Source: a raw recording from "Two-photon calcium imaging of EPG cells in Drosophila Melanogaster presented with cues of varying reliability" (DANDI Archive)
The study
The authors image EPG neurons, the head-direction (compass) cells of the Drosophila central complex, in head-fixed flies walking on an air-supported ball, with a visual stripe and/or wind as direction cues. They ask how cue reliability shapes the head-direction signal and how cues are combined and learned.

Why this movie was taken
It is one recording of many, not chosen for what it shows. Adult female, fly 47 (60D05/GCaMP7f); wind is the only direction cue, in closed loop (it moves with the fly's own turns), before a block pairing stripe and wind. Two-photon imaging of the protocerebral bridge, which runs across the frame; each half maps the full circle of directions. GCaMP7f brightens with calcium. Top: fluorescence, mean of 12 planes. Bottom: rise above each pixel's 20th percentile in this clip; leftover brain movement also shows there. 183 frames, 0 to 59.48 s, about 0.33 s apart, each averaging 3 volumes; rigid in-plane motion correction, smoothed, fixed contrast. View rotated, possibly mirrored; scale not recorded. Cumulative heading (degrees): 0 at 0 s, -271 at 6 s, -57 at 9 s, -81 at 16.5 s, 3 at 18 s, about -20 from 28.5 to 40.5 s, 34 at 43.5 s, 121 at 52.5 s, 115 at 58.5 s.

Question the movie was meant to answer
Where along the bridge is EPG activity, and how, if at all, does it relate to the fly's turning when wind is the only cue?

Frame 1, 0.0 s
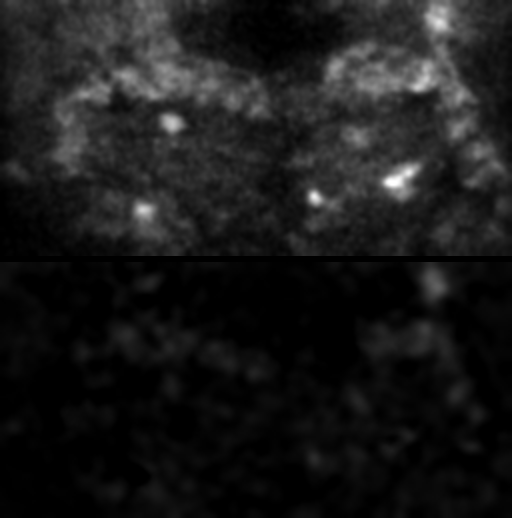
The EPG neurons are the fly's compass cells: each samples a wedge of the ellipsoid body and sends an axon to a glomerulus of the protocerebral bridge, where the two halves each carry a full map of heading. In other work, recurrent excitation through partner cells and broad inhibition, partly from Delta7 neurons, keep one patch of EPG activity alive. In the bridge it appears as a matched peak in each half. PEN neurons shift it as the fly turns, and sensory cues anchor it through ring neurons. Here wind, sensed by the antennae, is the only external direction cue, so the test is whether the peaks follow the fly's turns.

At the start, the EPG axons outline both halves as arched bands meeting near the midline, with the lateral arm of one half beaded into probable glomeruli. Calcium is only slightly above baseline: a weak rise is scattered along one half, while in the other it is somewhat clearer in the medial-to-middle part of the arch. No sharp matched pair stands out, so heading is not readable yet. Resting brightness alone does not show activity, and the compact bright spots off the bridge, including the one with the strongest rise, may be other processes or brain movement.

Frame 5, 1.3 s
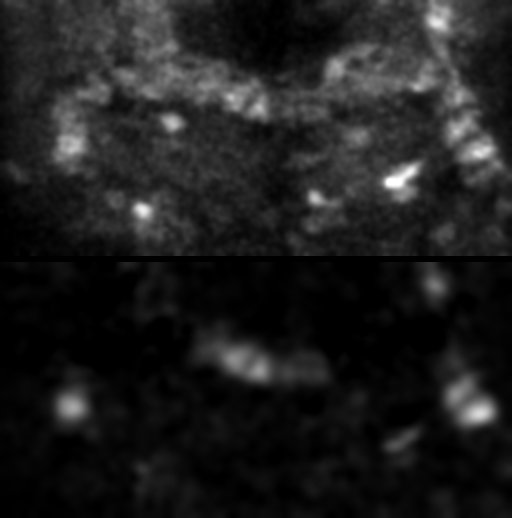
The compass bump is strengthening and moving through the EPG array. The faint rise over both arches at 0.0 s was probably a broad, weak version of the matched pair I could not make out then. By 0.7 s, calcium has concentrated near the medial end of one half and in the lateral arm of the other, so both peaks travel the same way along the bridge. By 1.3 s, two beaded glomeruli in that lateral arm are the strongest, while new activity lights the opposite half's lateral tip and weaker signal crosses the midline. That is what a circular map should do: activity reaching one end of a half re-enters at its other end.

The fly is already turning in the negative direction, by 92° in the first 1.5 s, so PEN neurons are probably pushing the bump. Between 0.7 and 1.3 s it moves about one glomerulus, close to the 40° or so the fly should turn in that time; the earlier peak is too diffuse to measure well. Wind and self-motion cannot be separated here. The brightening may also reflect turning, because EPG bump amplitude varies with turning speed in other work (PMC5440168).

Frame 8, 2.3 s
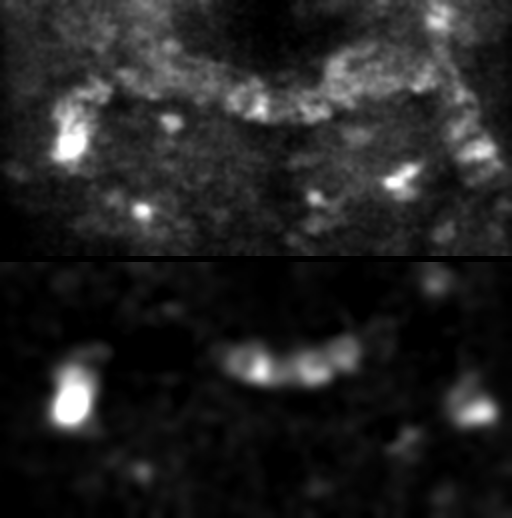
The bump is crossing the seam of the circular map, and the wrap suggested at 1.3 s now holds in both halves. As the leading EPG neurons are recruited, the lateral tip that had just lit brightens sharply by 1.6 s, changes little to 2.0 s, then spreads up its arm by 2.3 s. The opposite half's medial end brightens more slowly, and by 2.3 s its activity reaches the next, more lateral glomeruli. Behind them, the outer medial band of the first half and the inner of the two lateral glomeruli in the other are dimming, while the glomeruli at the seam stay active.

Four bright patches therefore probably represent one bump, split at the ends of each half, rather than two competing headings; slow GCaMP decay may prolong the trailing side. Calcium advances in the same sense in both halves, as expected if PEN input is carrying the bump through the negative turn. The uneven peak strength could reflect differences in labelling or imaging depth.

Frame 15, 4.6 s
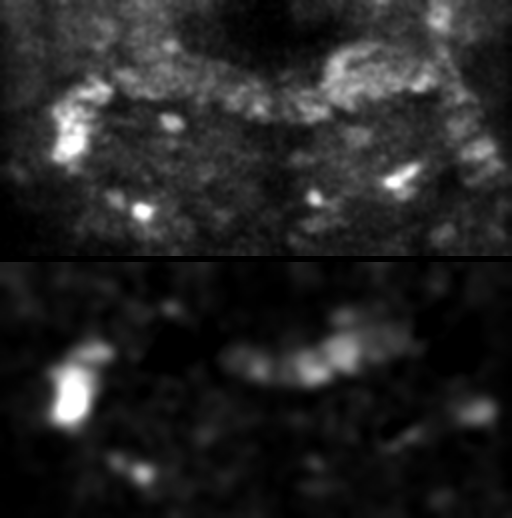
The bump did not move steadily: it slipped back across the seam, then advanced again. From 2.6 to 3.3 s, the newly recruited medial glomeruli of the second half dim, as does the first half's lateral tip, while the trailing first-half medial band and second-half lateral pair regain strength. The step back is about half a glomerulus, roughly 25°. By 3.9 s this has reversed. At 4.6 s, activity extends farther laterally in the second half and up the first half's arm to its bend, while both trailing ends are much weaker.

Because all four patches shift together and in opposition, one bump moving back and forth explains this better than slow GCaMP decay or local brain movement. The fly neither paused for long nor made a net counter-turn: heading goes from -92° at 1.5 s to -166° at 3 s and -248° at 4.5 s. A counter-turn briefer than those samples remains possible. More simply, the bump stalled for about a second and lost ground on a turn that continued, so self-motion drive was not integrated fully. PEN input may have been too weak or a wind signal may have held the bump back, but nothing here reports which. Since 1.5 s it has moved about 70° while the fly turned about 155°.

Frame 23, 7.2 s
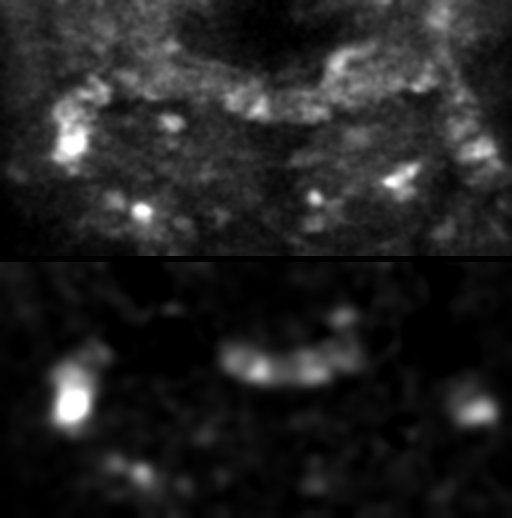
The bump reaches its farthest advance at about 5.9 s, then reverses, close to when the fly's heading turns around: cumulative heading is -271° at 6 s, -188° at 7.5 s and -57° at 9 s. Up to 5.9 s, EPG activity recruits one more lateral glomerulus in the second half and extends past the bend of the first half's arm, while the second half's lateral arm nearly goes silent. From 6.2 s those leading sites fade, and by 7.2 s the first-half medial band and second-half lateral arm are stronger than at 4.6 s. The matched reversal in both halves suggests the opposite PEN population now dominates, though returning wind could also pull the bump back.

My prediction of much farther travel by 6 s failed because the turn was nearly finished: heading falls only 23° more after 4.5 s, and the bump advances about half a glomerulus, which fits. The return by 7.2 s, a little over one glomerulus or about 60°, also matches the turn so far. Over the whole negative turn from 1.5 s, though, the bump covered only about half of the fly's rotation, most of the shortfall arising during the stall at 2.6-3.6 s.

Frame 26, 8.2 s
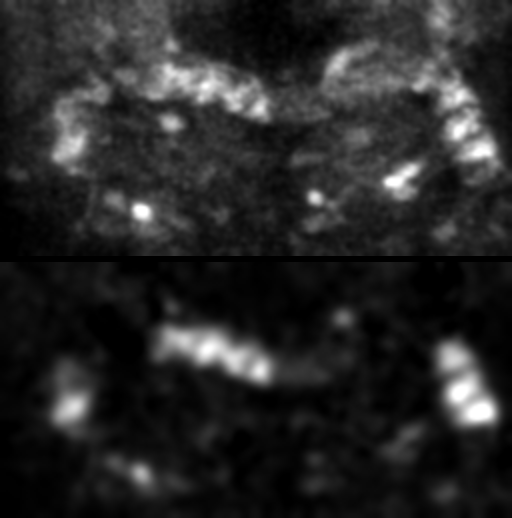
The compass bump is now being swept rapidly back across the seam, opposite to its earlier advance. The return is gradual at first: through 7.5 s the four patches barely change, and by 7.8 s the second half's medial end is dimming while its lateral arm strengthens. By 8.2 s, EPG activity has spread roughly two glomeruli farther in both halves, laterally along the first half's medial band and medially up the second half's lateral arm. The first half's lateral tip fades too, but remains visible.

This fits the fly's large positive turn, +214° between 6 and 9 s, so opposite turns now go with opposite bump movement. The brightening and matched shift suggest a burst of turn-driven PEN input, although returning wind could contribute. The active patches are broad probably because the bump moves within one averaged frame and GCaMP7f decays slowly, so the residual tip is likely a trailing signal rather than a second heading.

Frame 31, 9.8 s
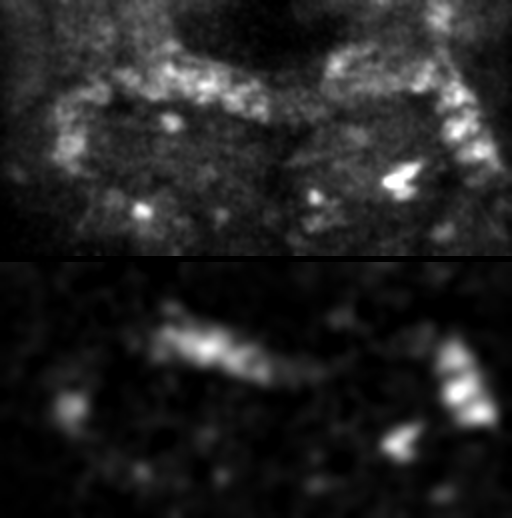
The compass bump has stopped sweeping and is settling, as the EPG network should do when turning drive falls. Activity stays in the first half's medial band and the second half's lateral arm. The seam side weakens: the first half's lateral tip fades most by 9.2 s, its medial end dims, and by 9.8 s the middle of the second half's three lateral glomeruli leads. This is a small redistribution in the direction of the preceding sweep, not another rapid shift.

Heading is -57° at 9 s and -52° at 10.5 s, so the big turn is over, with recurrent excitation or steady wind now holding the bump. From its farthest point at 5.9 s the bump has returned by about 150° while the fly turned 214°, so it follows the direction of the turn but not its full size. The lateral tip still glows faintly 1.6 s after the sweep, so I would amend my 8.2 s reading: GCaMP decay may explain much of the fade, but weak ongoing activity at the bump's flank probably explains what remains.

The forked process outside the bridge brightens just after the bump arrives in the second half's lateral arm. It lies nearby and could be a neurite of those EPG neurons with slower calcium, although another process or slow axial movement could look similar.

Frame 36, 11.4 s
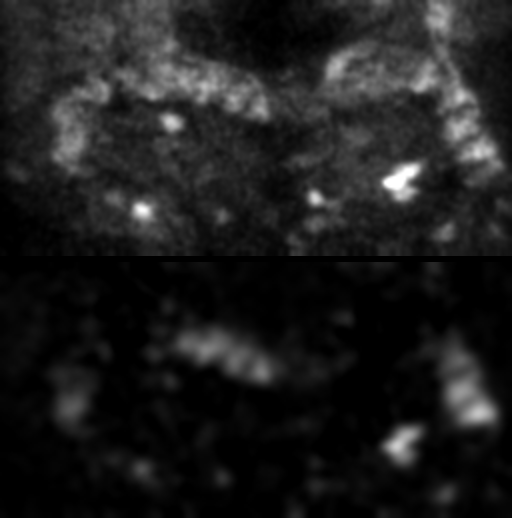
The compass bump is weakening almost in place, as expected if the fly has become quieter after its large turn: heading stays between -52° and -57°. EPG activity falls in both the first half's medial band and the second half's lateral arm while the bump still occupies the same glomeruli. In other work, EPG bump amplitude is lower when flies turn more slowly (PMC5440168), though forward walking speed isn't given here. The decline takes more than a second, so it probably reflects falling activity as well as GCaMP decay. Non-bridge spots stay bright, which argues against a general loss of focus.

The loss is uneven: the band's lateral edge and the second arm's inner glomerulus fade most, leaving the outermost glomerulus strongest. This amounts to a drift of less than half a glomerulus back toward the seam. The fly hardly turns in this interval, so the sweep's leading edge fading, or slow drift of a weakening bump, explains it better than a turn. The first half's lateral tip holds until about 10.8 s before dimming, supporting weak ongoing flank activity.

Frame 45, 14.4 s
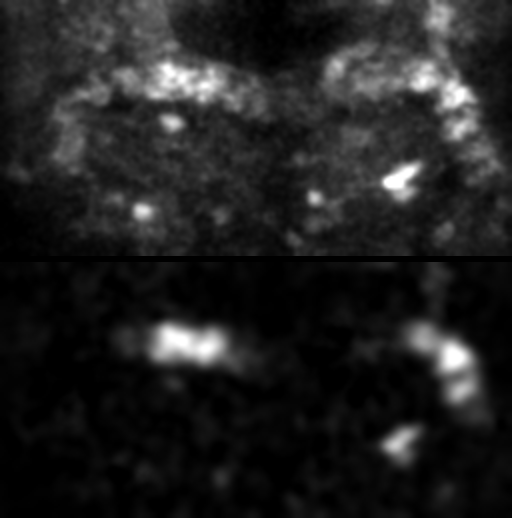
The compass bump has woken from its quiet state: EPG activity sharpens, brightens and jumps away from the seam, in the positive-turn direction. Until 13.7 s it stays dim and broad but creeps that way by a little more than half a glomerulus, so the drift toward the seam at 11.4 s did not continue. Then, within 0.7 s, calcium rises steeply, and both peaks move about one glomerulus, laterally along the first half's band and medially up the second half's arm to its bend. Trailing glomeruli dim.

The jump has a turn to go with it: heading rises 23°, from -63° at 13.5 s to -40° at 15 s, so PEN drive during a small positive turn probably supplies both shift and gain. The bump moves somewhat farther than that net turn. The slow creep before it does not fit turning, because heading falls slightly from -57° at 12 s to -63° at 13.5 s; drift of the weak bump or a wind correction could cause it.

The first half's lateral tip lasted until 13.7 s, too long for GCaMP decay alone, then vanished. Stronger inhibition, perhaps through Delta7 neurons, probably suppresses the flanks as the peak grows.

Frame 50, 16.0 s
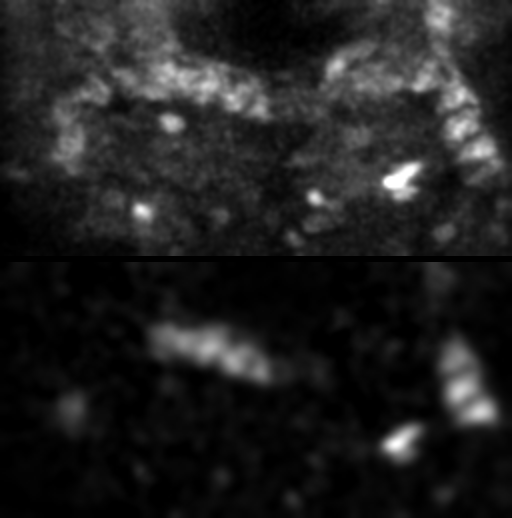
The compass bump is sliding back toward the seam, in the negative-turn direction, undoing the jump at 14.4 s. Until 15.0 s the EPG peaks weaken slightly but barely move. Activity then passes outward along the second half's arm: the glomerulus at the bend goes quiet and the outermost becomes one of the two strongest. In parallel, the first half's band dims laterally and brightens medially. Both peaks shift by roughly one glomerulus while losing amplitude.

A negative turn shifting the PEN balance is the likely cause: heading falls 41°, from -40° at 15 s to -81° at 16.5 s, close to the bump's own shift of about 45°. So the small positive turn at 14.4 s was indeed undone by an opposite one, and the bump followed both. By 16.0 s it is back where it was at 9.8 s. A wind correction could still contribute.

The first half's lateral tip glows faintly again by 16.0 s, as expected if it is the bump's flank wrapping around the map. If tracking holds, the +84° turn by 18 s should reverse this shift.

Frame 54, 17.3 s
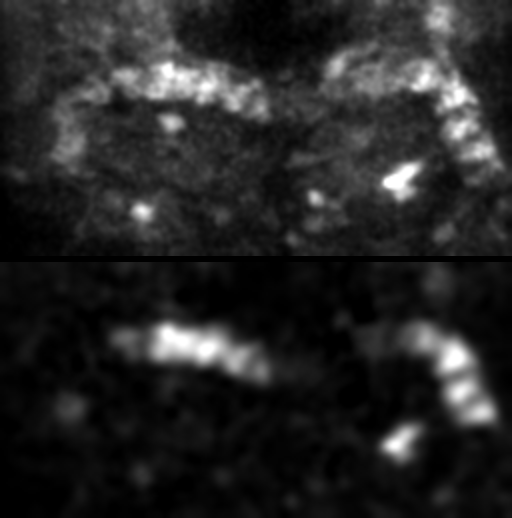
The compass bump reverses as predicted, and this is the clearest match to turning so far. EPG activity first keeps sliding toward the seam as the negative turn ends: by 16.7 s the first half's medial end and lateral tip are bright, weak signal reaches across the midline, and the second half's outer pair dominates. At 17.0 s the tip is already fading and the bend of the second half's arm is being recruited. By 17.3 s both peaks have brightened and moved about one and a half glomeruli, laterally along the first half's band and medially around that bend.

Heading rises from -81° at 16.5 s to 3° at 18 s, so PEN input during this positive turn probably drives both shift and gain; changing wind could add to it. The bump has gone about 65° so far, with the 84° turn probably still under way, though the measure is coarse.

The tip loses most of its calcium within 0.7 s, perhaps helped by inhibition, which supports ongoing flank activity, rather than slow GCaMP decay, behind its earlier lingering glow.

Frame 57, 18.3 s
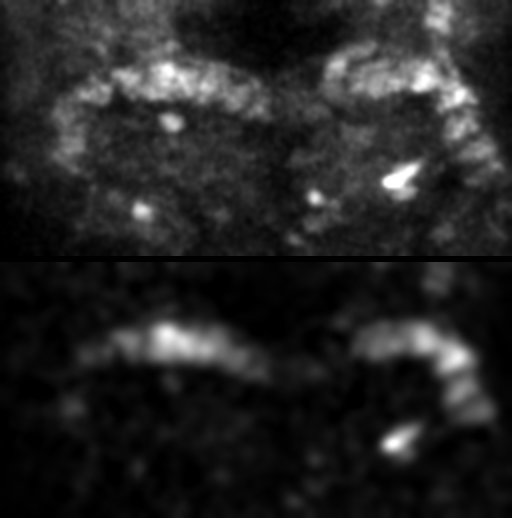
The compass bump is still moving in the positive-turn direction, but more slowly and with falling amplitude, as expected if the turn is ending: heading reaches 3° at 18 s and is -3° at 19.5 s. Weak calcium spreads medially along the second half's arch and laterally toward the bend of the first half's arm, while the second half's outermost glomeruli and the first half's medial end fade. The strongest glomerulus in the second half stays at the bend, so the bump's centre has probably shifted by less than one glomerulus.

The trailing fade could be GCaMP decay exposing a move already made, but decay cannot create the new leading activity: EPG neurons ahead of the bump are being recruited. Waning PEN drive probably explains both the slowing and the loss of gain, though the wind's pull is still not separable.

Total travel since 16.7 s is now a little over two glomeruli, about 100°, against a turn of 84°. Within the accuracy of this measure, this turn was tracked nearly one to one, unlike the large turns before 9 s.

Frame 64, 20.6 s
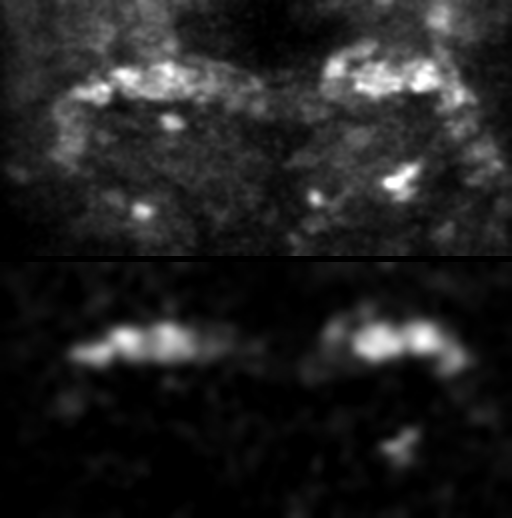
The compass bump keeps moving in the positive-turn direction after the fly has stopped turning, first slowly and then with a quick step. From 18.3 to 19.9 s, EPG activity passes from the bend of the second half's arm to the next medial glomerulus while the peaks stay soft. By 20.6 s that glomerulus and its medial neighbour are bright, weak signal reaches toward the half's medial end, and the lateral arm is nearly silent. The first half matches: activity strengthens laterally to its bend as its medial end fades.

Both peaks have moved a little over one glomerulus, about 50°, yet heading is 3° at 18 s, -3° at 19.5 s and 5° at 21 s. No net turn accounts for this, so the bump has shifted relative to heading. Drift of the network, or a pull from the wind signal toward a different anchor, could do it; a very brief turn and return would not leave the bump displaced. Inhibition and GCaMP decay probably clear the trailing side. Since 16.7 s the bump has travelled about 150°, well beyond the 84° turn.

The forked process dims as activity leaves the second half's lateral arm, just as it brightened when the bump arrived there, so it may belong to the neurons of that arm.

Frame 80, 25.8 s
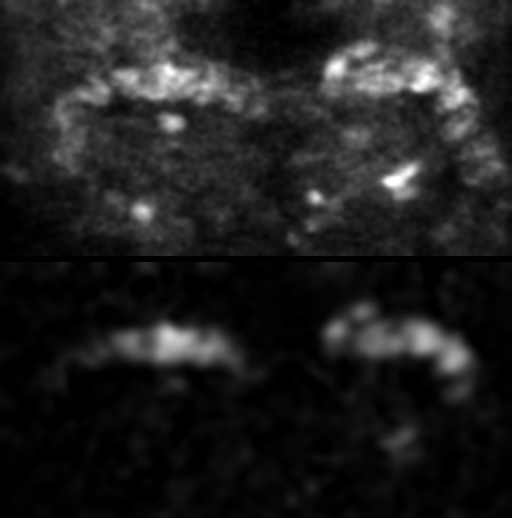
The compass bump loses strength and holds its displaced position, then begins to step back in the negative-turn direction. From 20.6 to 22.2 s, EPG calcium falls, most clearly in the first half, while the same glomeruli stay active. The bump remains soft and broad, with little net movement, until 25.5 s, as if turning drive had dropped and recurrent excitation were holding it. By 25.8 s, activity has left the first half's bend and strengthened in its medial band, while the second half has regained the bend of its arm. Both peaks have moved by roughly half a glomerulus, and the first half's has sharpened.

Heading stays between 5° and -8° from 21 to 25.5 s, so for about five seconds the bump sat roughly one glomerulus away from where the same heading had placed it at 18.3 s. That is a temporary offset between map and heading, not an excursion made and undone by turning. The fly is beginning a small negative turn, of about 10°, as the step back starts; it might trigger the step, but a wind correction or network drift could do the same.

The second half's medial end stays lit as its arm brightens, so its bump is broader than the first half's, possibly through weaker local inhibition or uneven sampling.

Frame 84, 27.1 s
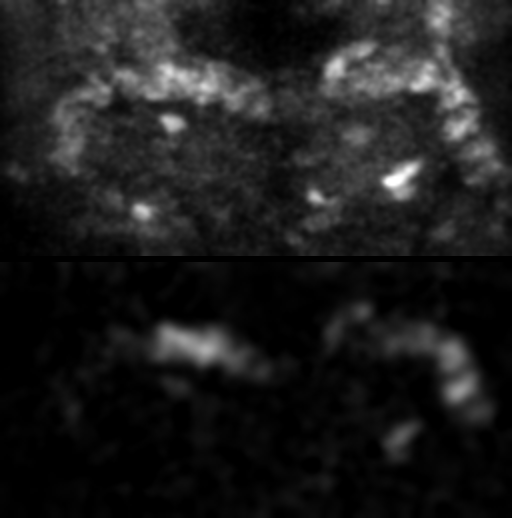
The compass bump continues back toward the seam, extending the negative-direction step at 25.8 s while losing strength. By 26.1 s EPG activity has left much of the second half's arch and peaked just beyond the arm's bend; by 27.1 s the next outer glomerulus, the middle of the lateral three, leads slightly. In parallel, the first half's band dims laterally and weak calcium reaches its medial end. Both peaks have moved by about one glomerulus, fastest at first.

Since 25.5 s the bump has gone back about 65°, but heading falls only 11° between 25.5 and 27 s. The direction agrees with the turn; the size does not, so most of this is probably a correction of the earlier offset, by wind or by the network's own drift, rather than PEN-driven tracking. At 27.1 s heading is -19° and the bump lies about half a glomerulus seaward of its 18.3 s position, when heading was near 3°. The earlier relation between bump and heading has therefore been restored, and the map shows no lasting slip.

The second half's medial end fades but keeps a faint glow, perhaps GCaMP decay or weak activity left behind there.

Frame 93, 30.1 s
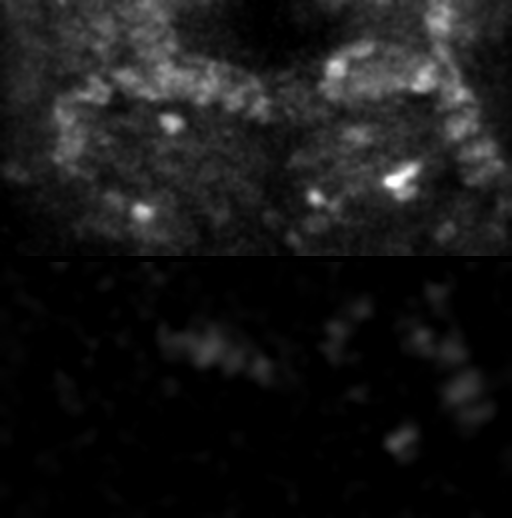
The compass bump is losing strength almost in place, now as the fly's heading settles: heading stays near -20° from 28.5 s. EPG calcium falls gently until about 28.8 s, then faster, leaving a faint medial band in the first half and faint lateral glomeruli in the second by 30.1 s. Stopping probably withdraws PEN drive and lowers network gain, so here wind alone does not appear to keep the bump strong. The forked process and other non-bridge spots stay bright, arguing against lost focus.

The first half's lateral edge and the second arm's bend fade most, a slight seamward bias that may only be trailing activity dying away. The second half's medial glow lasts the full 3 s while the main peaks collapse, favouring weak residual activity over GCaMP decay.

While it is still readable, until about 28.8 s, the bump lies roughly one glomerulus away from its 10-12 s position, when heading was near -55°. That fits the 35° difference in heading, so the map keeps roughly the same relation to heading as before the excursion at 20.6 s.

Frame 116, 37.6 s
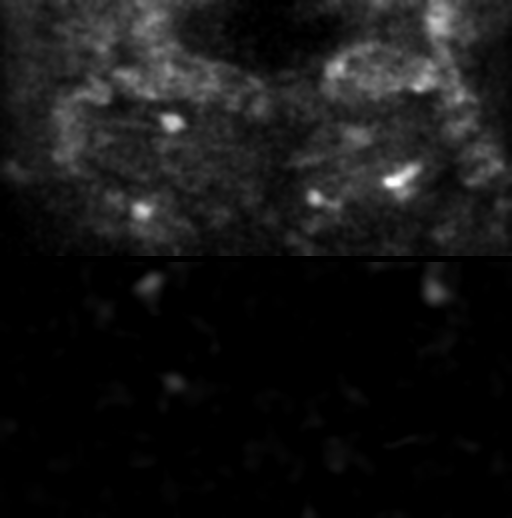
The compass bump subsides almost to baseline while heading stays near -20°, so the fly has probably stopped turning and withdrawn PEN drive. EPG calcium drops most between 30.1 and 32.7 s, then flickers faintly in the first half's medial band and around the second arm's bend and outer glomeruli until 35.0 s, with no consistent drift. By 37.6 s no matched pair is readable. The second half's medial glow soon fades; its isolated return at 36.3 s is too brief to call a heading shift.

Wind, if still blowing, is therefore not enough to keep the bump strong. Weak activity may persist, though: this long quiet period helps set the 20th-percentile baseline, which could hide it. The forked process's rise now fades too while processes above the bridge brighten, so my 30.1 s argument against focal change was too firm, although the glomeruli remain visible.

If the network keeps a hidden heading memory, the bump should reappear near its last position when turning resumes.

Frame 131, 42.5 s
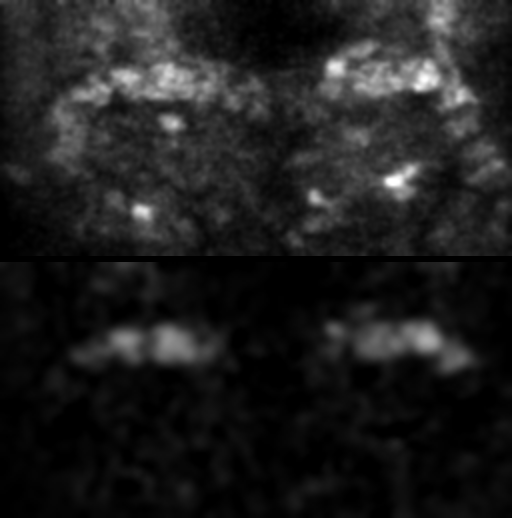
The compass bump reawakens about one glomerulus from where it faded, so any hidden heading memory was kept only approximately. EPG neurons stay near baseline until 39.9 s. By 40.5 s faint calcium returns in the first half's medial band and around the bend of the second half's arm, already shifted in the positive-turn direction from the last readable peaks although heading is still -22°. It stays weak through 41.8 s, then rises steeply by 42.5 s, spreading laterally to the first half's bend and strengthening at and medial to the second half's bend. Both halves therefore move farther in the positive-turn direction, by a little over half a glomerulus.

Heading goes from -22° at 40.5 s to -2° at 42 s and 34° at 43.5 s, so PEN drive from this turn probably supplies the later gain and shift, which are about the size of the turn. The initial offset came before any recorded turn. Persistent subthreshold activity that drifted during the quiet period could explain it, but wind could equally have re-anchored the bump as it revived.

The processes above the bridge fade as the bump returns, suggesting some focal change, though this would not easily produce matched peaks.

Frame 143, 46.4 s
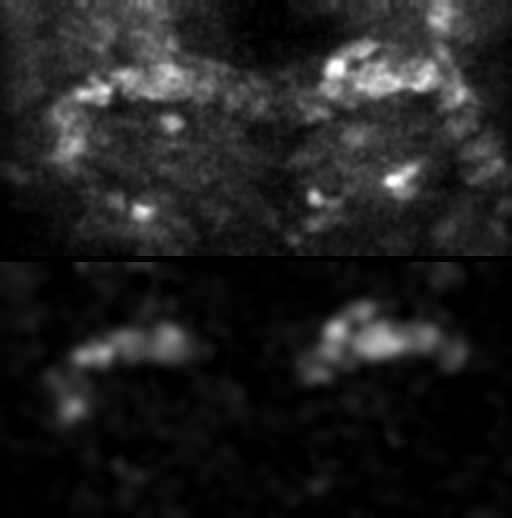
The compass bump keeps advancing in the positive-turn direction, slowly at first and then more clearly, until its leading edge nears the far ends of both maps. EPG peaks soften slightly through 43.8 s and brighten at 44.4 s almost in place. Activity then builds at the second half's medial end, and by 46.4 s the second half's peak has moved medially from the arm's bend as the lateral side dims. In parallel, the first half strengthens at its bend, loses its medial edge, and its lateral tip lights up, after only faint signal there from 44.4 s.

The tip was dark beforehand and lies ahead of the bump, so these neurons are being recruited; GCaMP decay cannot explain it. The centre has moved only about one glomerulus. Heading climbs from 34° at 43.5 s to 121° at 52.5 s, so moderate PEN drive from this turn is the likely cause, with wind possibly contributing. If tracking continues, the bump should next cross the seam from this side, lighting the first half's medial end and the second half's lateral arm.

